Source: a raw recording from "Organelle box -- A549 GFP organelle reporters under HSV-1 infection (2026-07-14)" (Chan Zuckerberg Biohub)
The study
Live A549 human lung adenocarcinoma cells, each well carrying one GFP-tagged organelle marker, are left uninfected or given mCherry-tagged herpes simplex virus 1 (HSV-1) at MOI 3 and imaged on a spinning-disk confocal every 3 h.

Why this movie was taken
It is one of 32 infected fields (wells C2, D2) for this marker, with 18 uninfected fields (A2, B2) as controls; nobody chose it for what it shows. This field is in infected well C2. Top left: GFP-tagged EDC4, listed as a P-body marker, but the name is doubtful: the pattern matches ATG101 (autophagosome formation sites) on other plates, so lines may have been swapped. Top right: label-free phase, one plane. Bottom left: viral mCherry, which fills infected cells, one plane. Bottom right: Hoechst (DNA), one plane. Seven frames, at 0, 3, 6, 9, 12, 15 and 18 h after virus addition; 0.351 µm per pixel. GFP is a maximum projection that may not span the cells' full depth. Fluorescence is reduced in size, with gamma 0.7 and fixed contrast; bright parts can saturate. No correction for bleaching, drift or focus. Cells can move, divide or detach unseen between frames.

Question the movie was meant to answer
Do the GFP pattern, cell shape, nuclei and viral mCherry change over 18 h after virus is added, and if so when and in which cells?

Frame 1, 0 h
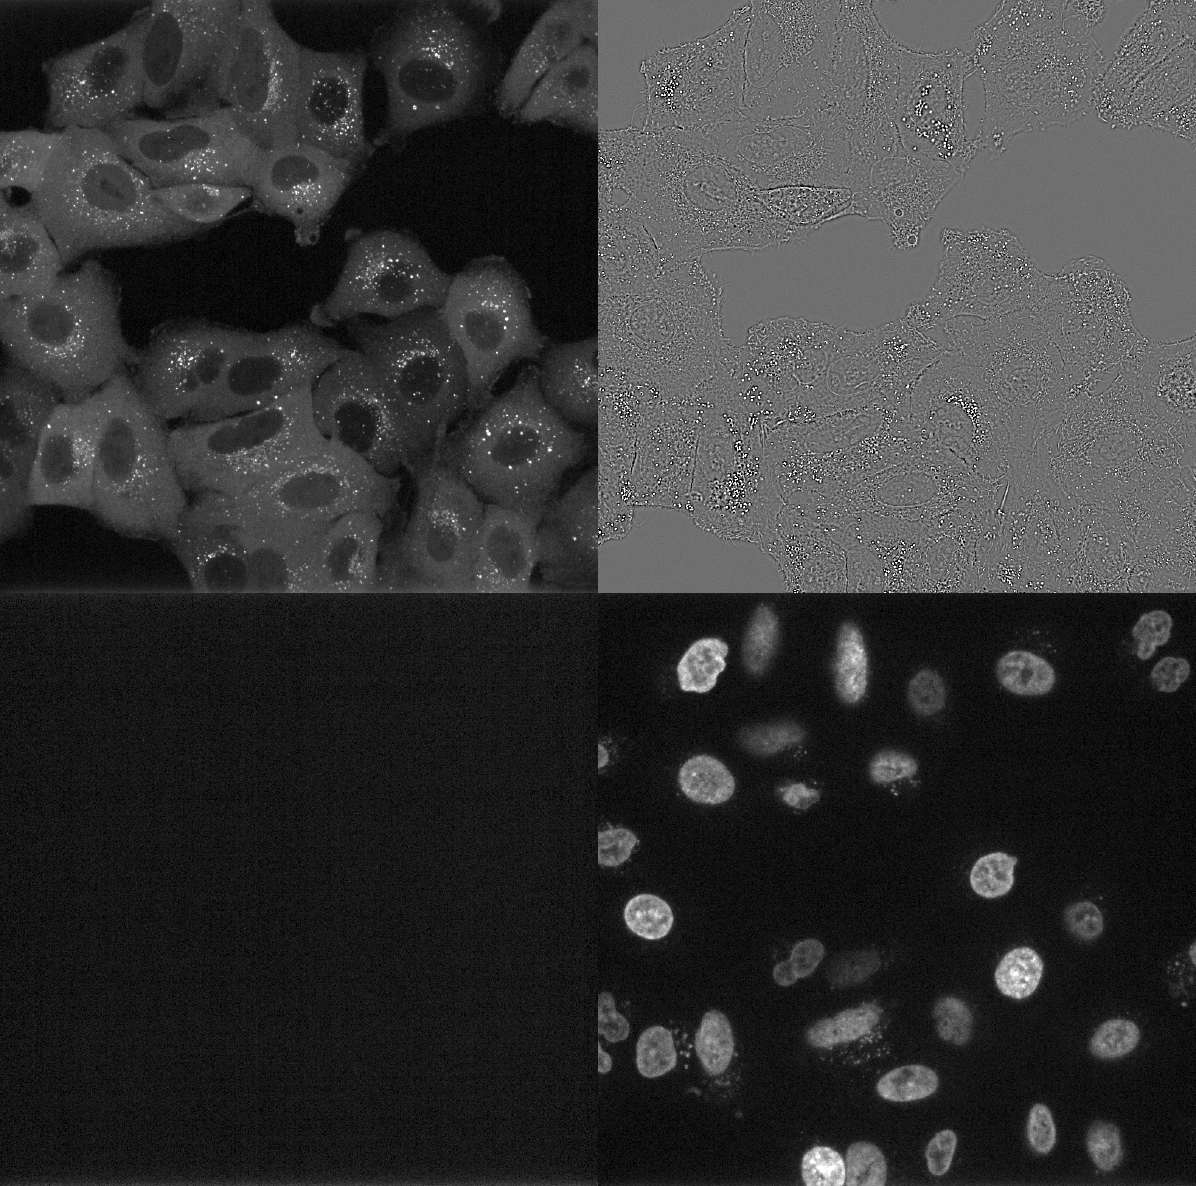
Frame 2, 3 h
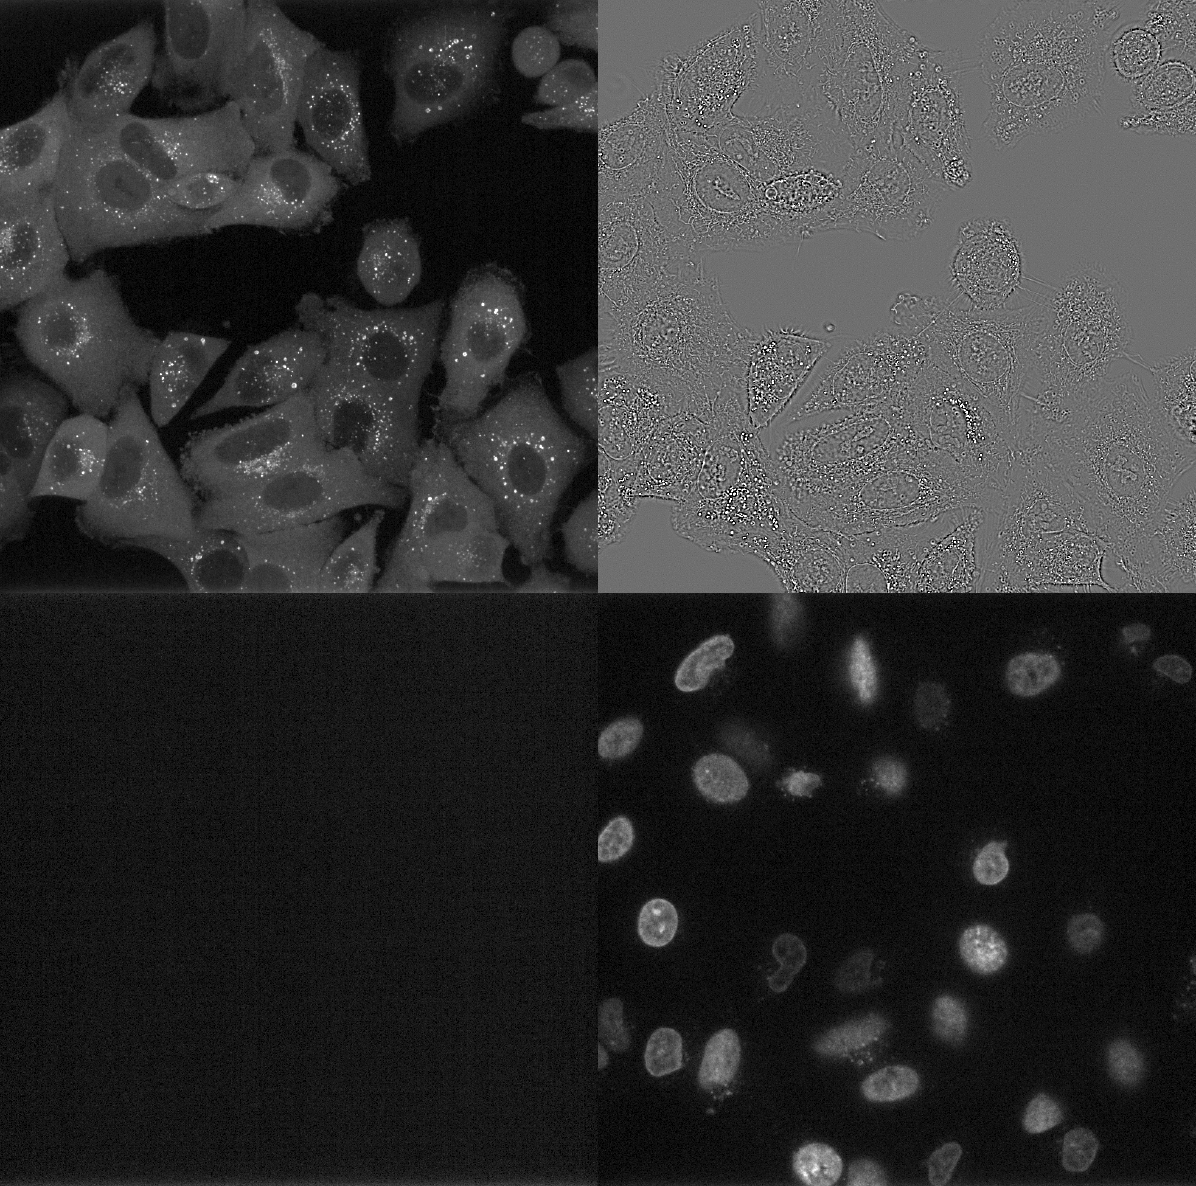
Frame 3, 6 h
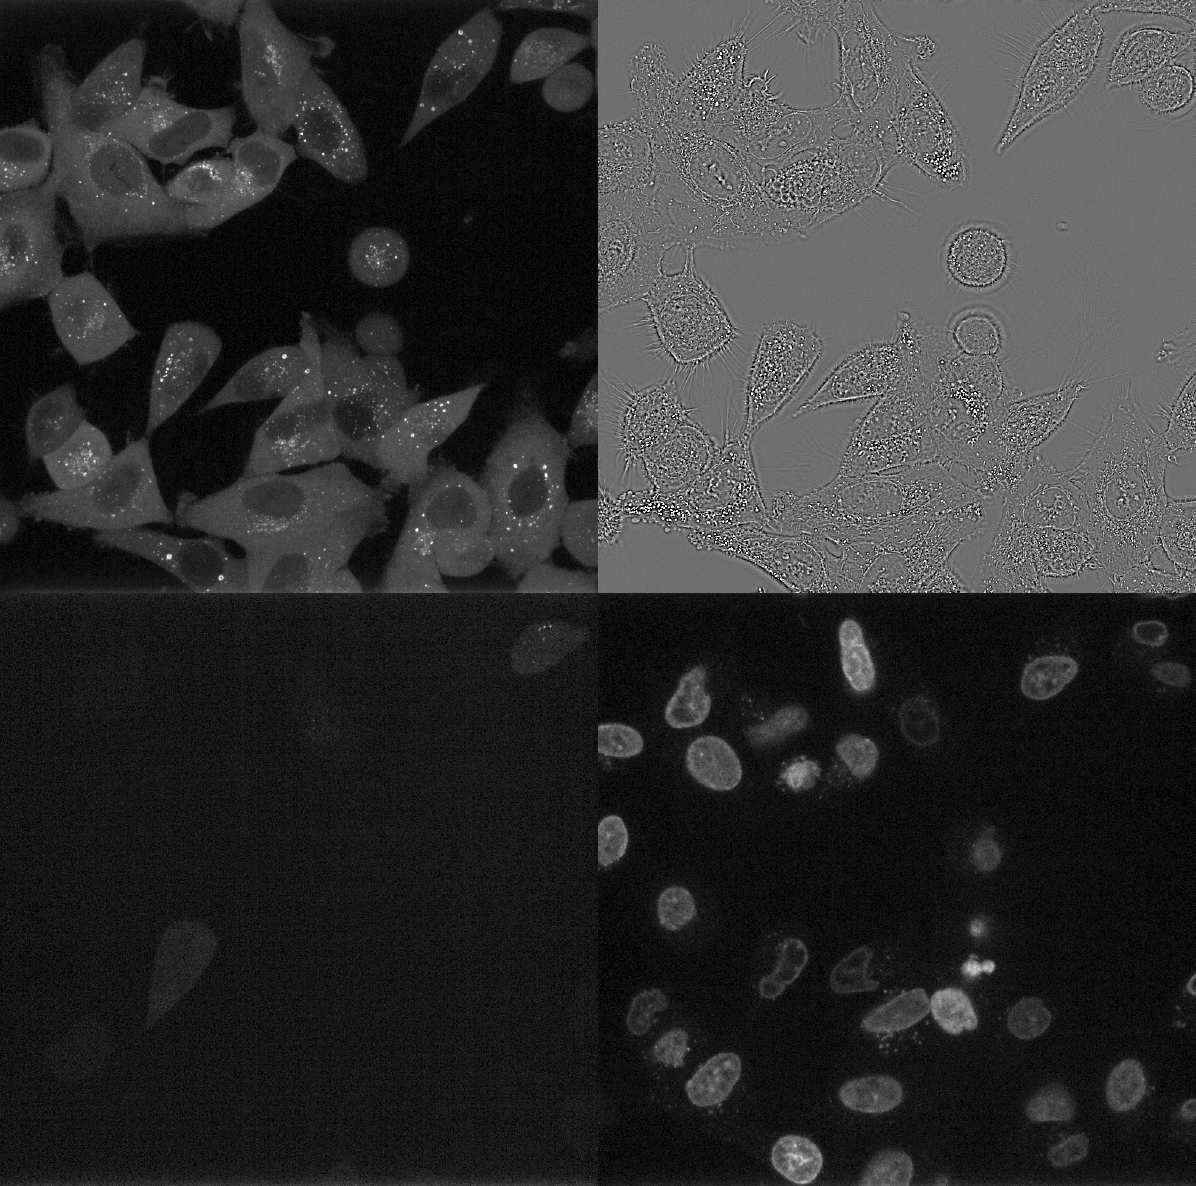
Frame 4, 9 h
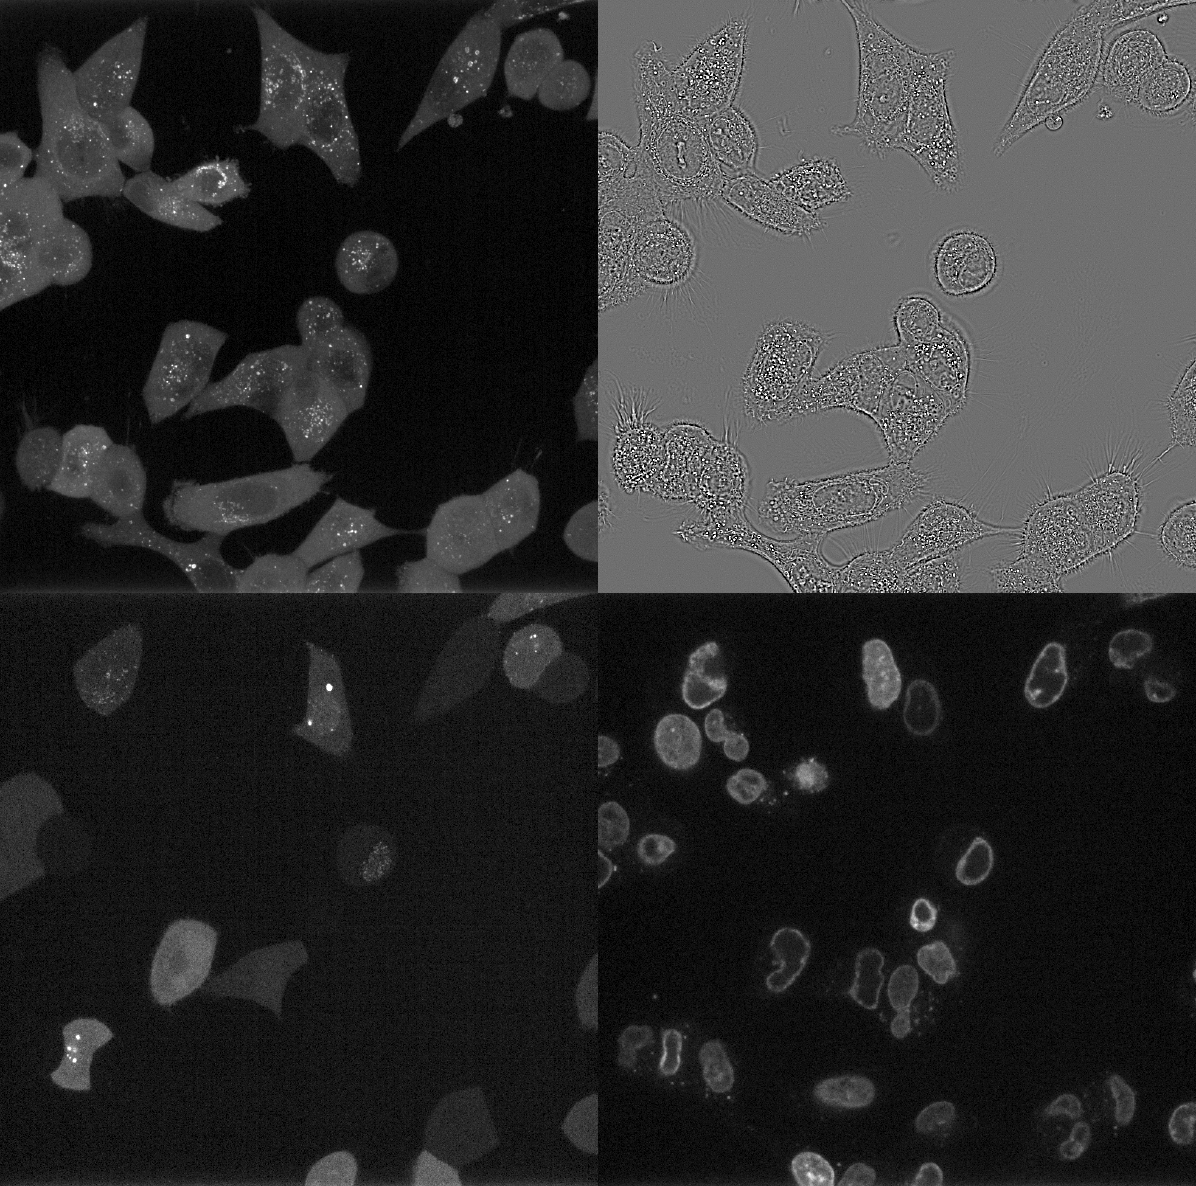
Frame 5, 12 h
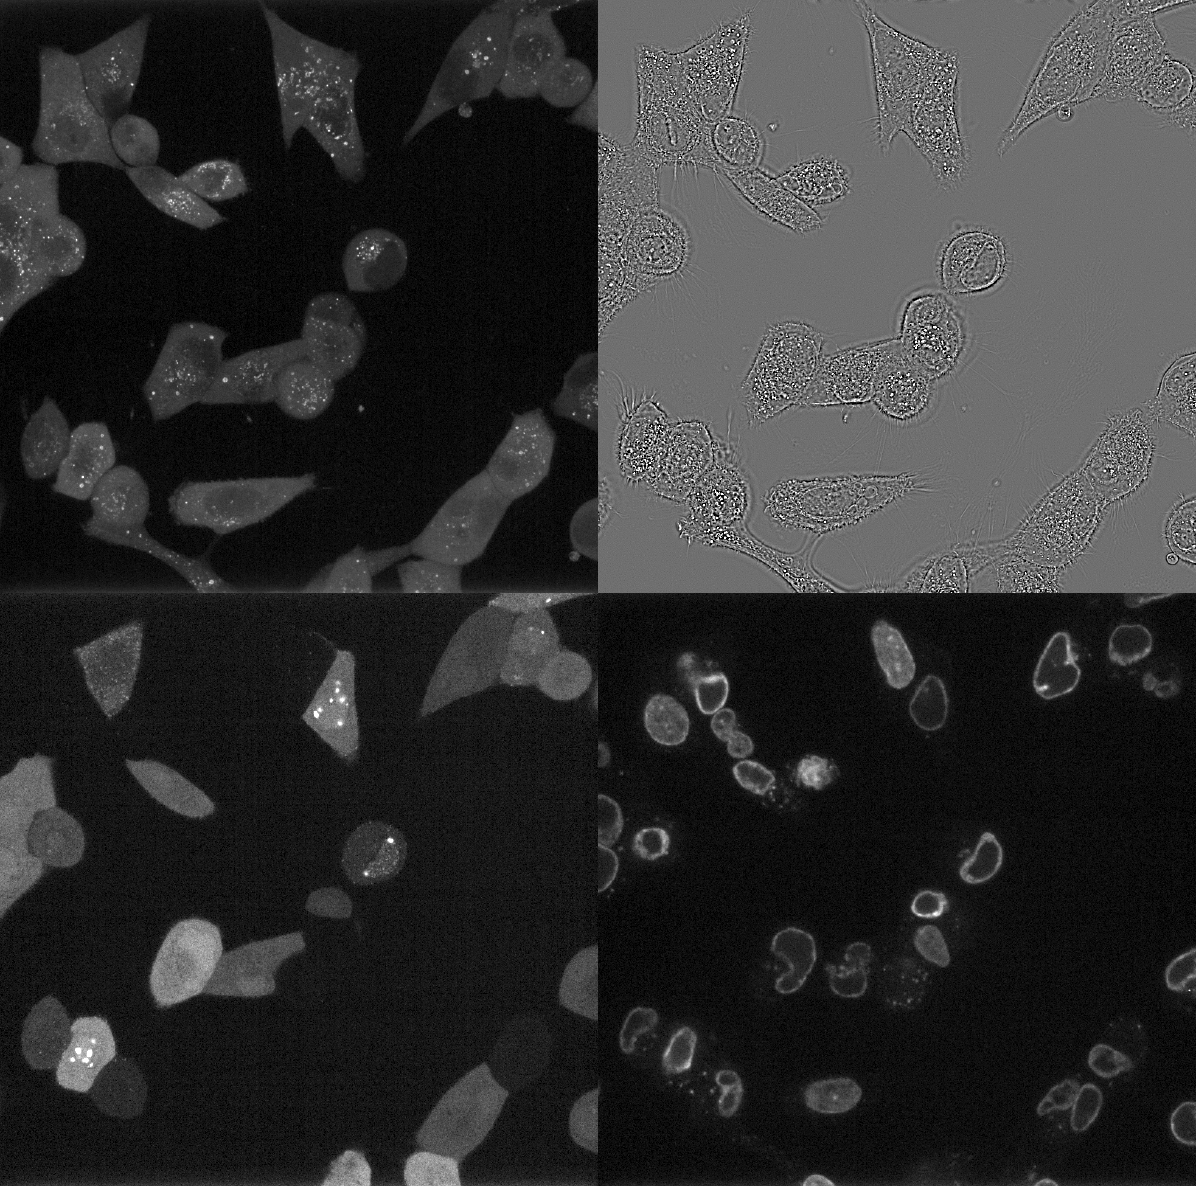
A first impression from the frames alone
Cells lose most of their spread area before most viral reporter accumulates, and retraction then nearly stops. Seen: cell cover falls from 69 to 65% by 3 h with no mCherry, to 47% by 6 h with only about seven faintly positive cells, and to about a third by 9 h. It then falls only to 30% by 18 h, while mCherry rises strongly. Uninfected fields fill in over the same period. Established: incoming tegument and immediate-early proteins act before late genes. Inference: a cell-wide loss of adhesion or rise in contractility is tied to entry or early expression, or to a signal from neighbours or inoculum, not to late viral load. The early drop also includes cells that stay mCherry-negative for hours, so a bystander or inoculum effect remains open.

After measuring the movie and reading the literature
Infected cells shrink before the virus glows
In four filmed fields of lung cells given herpes simplex virus, the cells pulled in and lost much of their spread area mostly before the virus's red reporter became bright, while cells in two uninfected fields kept spreading; this is probably the ordinary effect of the virus seen ahead of a slow or insensitive reporter, and its cause was not tested.

What cannot be tested comes first. No virus-free inoculum, inactivated virus, drug block or early reporter is among the movies, so the cause of the retraction stays open. Two checks also went against a tight link within single cells: at about 9 h cells without visible mCherry are as small as red ones, and rimmed chromatin does not mark the smaller ones.

What is seen is firm. In the main field, cover falls from 75% to 70, 52 and 37% at 3, 6 and 9 h, then stays at 34-35%. Label-free phase, a single plane that owes nothing to the GFP projection or its brightness, gives 77, 70, 57, 42 and then 37-40%. A phase threshold tuned on the last frame missed flat cells and blurred this timing. Segmented nuclei stay at 29-31 while median area per nucleus falls from 1145 to 468 µm² by 9 h. The cells shrink; they do not leave.

The reporter comes later. No mCherry is visible at 0 or 3 h and only about six faint cells at 6 h. By 6 h half or more of the eventual loss is done with 2% of final mCherry; by 9 h, 94% with 15%. Of ten usable tracks, seven shrank to 75% or less before turning red, four of them firmly; three did not. With frames 3 h apart, order within a cell is coarse.

It repeats in four of four infected fields from two wells and in neither of two control fields, which spread. Two wells per arm are few, and the D2 clock times are not given.

The reading is less sure. Accumulating mCherry must trail an early event, and its promoter is not stated. In the last frames 72-90% of infected-field cell area is red, and at frames 3-4, 27-56% of mCherry-negative nuclei are rimmed against 3-10% in controls, so many early negatives are probably infected already; this is inference. A bystander or inoculum effect is not excluded. The plateau needs no switch: areas settle near that of an already round cell.

HSV-1 rounding is known. The nearest opened paper, PMC7948757, puts it with first late-gene signal in fibroblasts; PMC6249643 sees it from 8-10 h in HeLa. Ten searches found no spread-area curve against reporter onset in A549. What is left as new is that curve, a modest addition.

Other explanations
1. Bystander or inoculum effect (medium change, soluble factor, debris), about 18%. For: negative and positive cells are alike at about 9 h (C2_7 438 v 616 µm², p=0.21; C2_14 649 v 638, p=1.0; D2_5 frame 4 472 v 532, p=0.65), and negatives are even smaller in D2_15 frame 4 (407 v 708, p=0.03); area does not follow the rim. Against: most cell area becomes positive; loss continues to 9 h; some cells stay spread to 6 h beside retracted ones. Not excluded.
2. Entry or tegument effect needing no viral gene expression, about 10%. For: cover already lower at 3 h (GFP 75 to 70%, phase 77 to 70%). Against: most loss falls at 3-9 h.
3. Late-load effect only: unlikely (about 2%); area is mostly lost while mCherry is low, and among positive cells brightness does not go with smaller area.
4. Detachment, GFP dimming or projection artefact: rejected (stable nuclei; one-plane phase agrees).
5. Phototoxicity or well position: disfavoured, since controls under the same frame spacing spread, but only two wells per arm exist.

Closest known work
Nearest: PMC7948757 (opened in passages). ICP0/gC dual-reporter HSV-1 in fibroblasts (HFF), MOI 3 mostly; ICP0 visible from 2-3 h; cells usually change shape and start to round in stage 3, when gC-mCherry appears. Same: rounding staged against viral reporters in live cells. Differs: other cell type, rounding placed with a late gene, no spread-area curve in the passages read. Left as new here: a spread-area time course in A549 with most loss ahead of visible reporter, which is a modest addition.
PMC6249643 (opened in passages): HSV-1-GFP in HeLa, MOI 10, CPE from 8-10 h; no images between 0 and 8 h for HSV-1. Same kind of change, later first sighting.
PMC5215335 (opened in passages): pUL7-pUL51 stabilises focal adhesions; mutant-infected cells round faster. Adhesion mechanism, fixed cells, 8-16 h.
PMC5671993 (opened in passages): mCherry onset in Vero at MOI 5 varies by over 3 h, mostly 100-300 min. Supports asynchrony.
PMC5676043 and PMC10385634, both opened in passages: single-cell predictors of infection, and Rap1b activation from 6 h with actin remodelling; no area outcome in the passages read.

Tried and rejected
Detachment: nuclei stable at 29-31. Threshold artefact: three thresholds agree. Drift, saturation: small.
GFP projection or dimming: the first phase measure was uninformative (near 90%, halos fill the mask). A second, with the threshold tuned on the last frame, under-detected flat cells: main field only 56.5, 54.2, 50.6, 39.7% and C2_14 flat from 3 to 6 h (55.5, 56.7%), which went against the timing. A third at fixed thresholds 6, 8 and 11, positive-tested by finding the controls' spreading, gave the early fall in all infected fields.
Watershed tracks: 10 of 14 usable, 3 of those 10 against the claim. Positive cells smaller than negative ones: only in D2_5 frame 3 (441 v 688 µm², p=0.04); reversed in D2_15 frame 4. Rim predicts area in negatives: no. Brightness predicts smaller area: no; mostly zero or positive. C2_14 frame 1 dropped as out of focus.

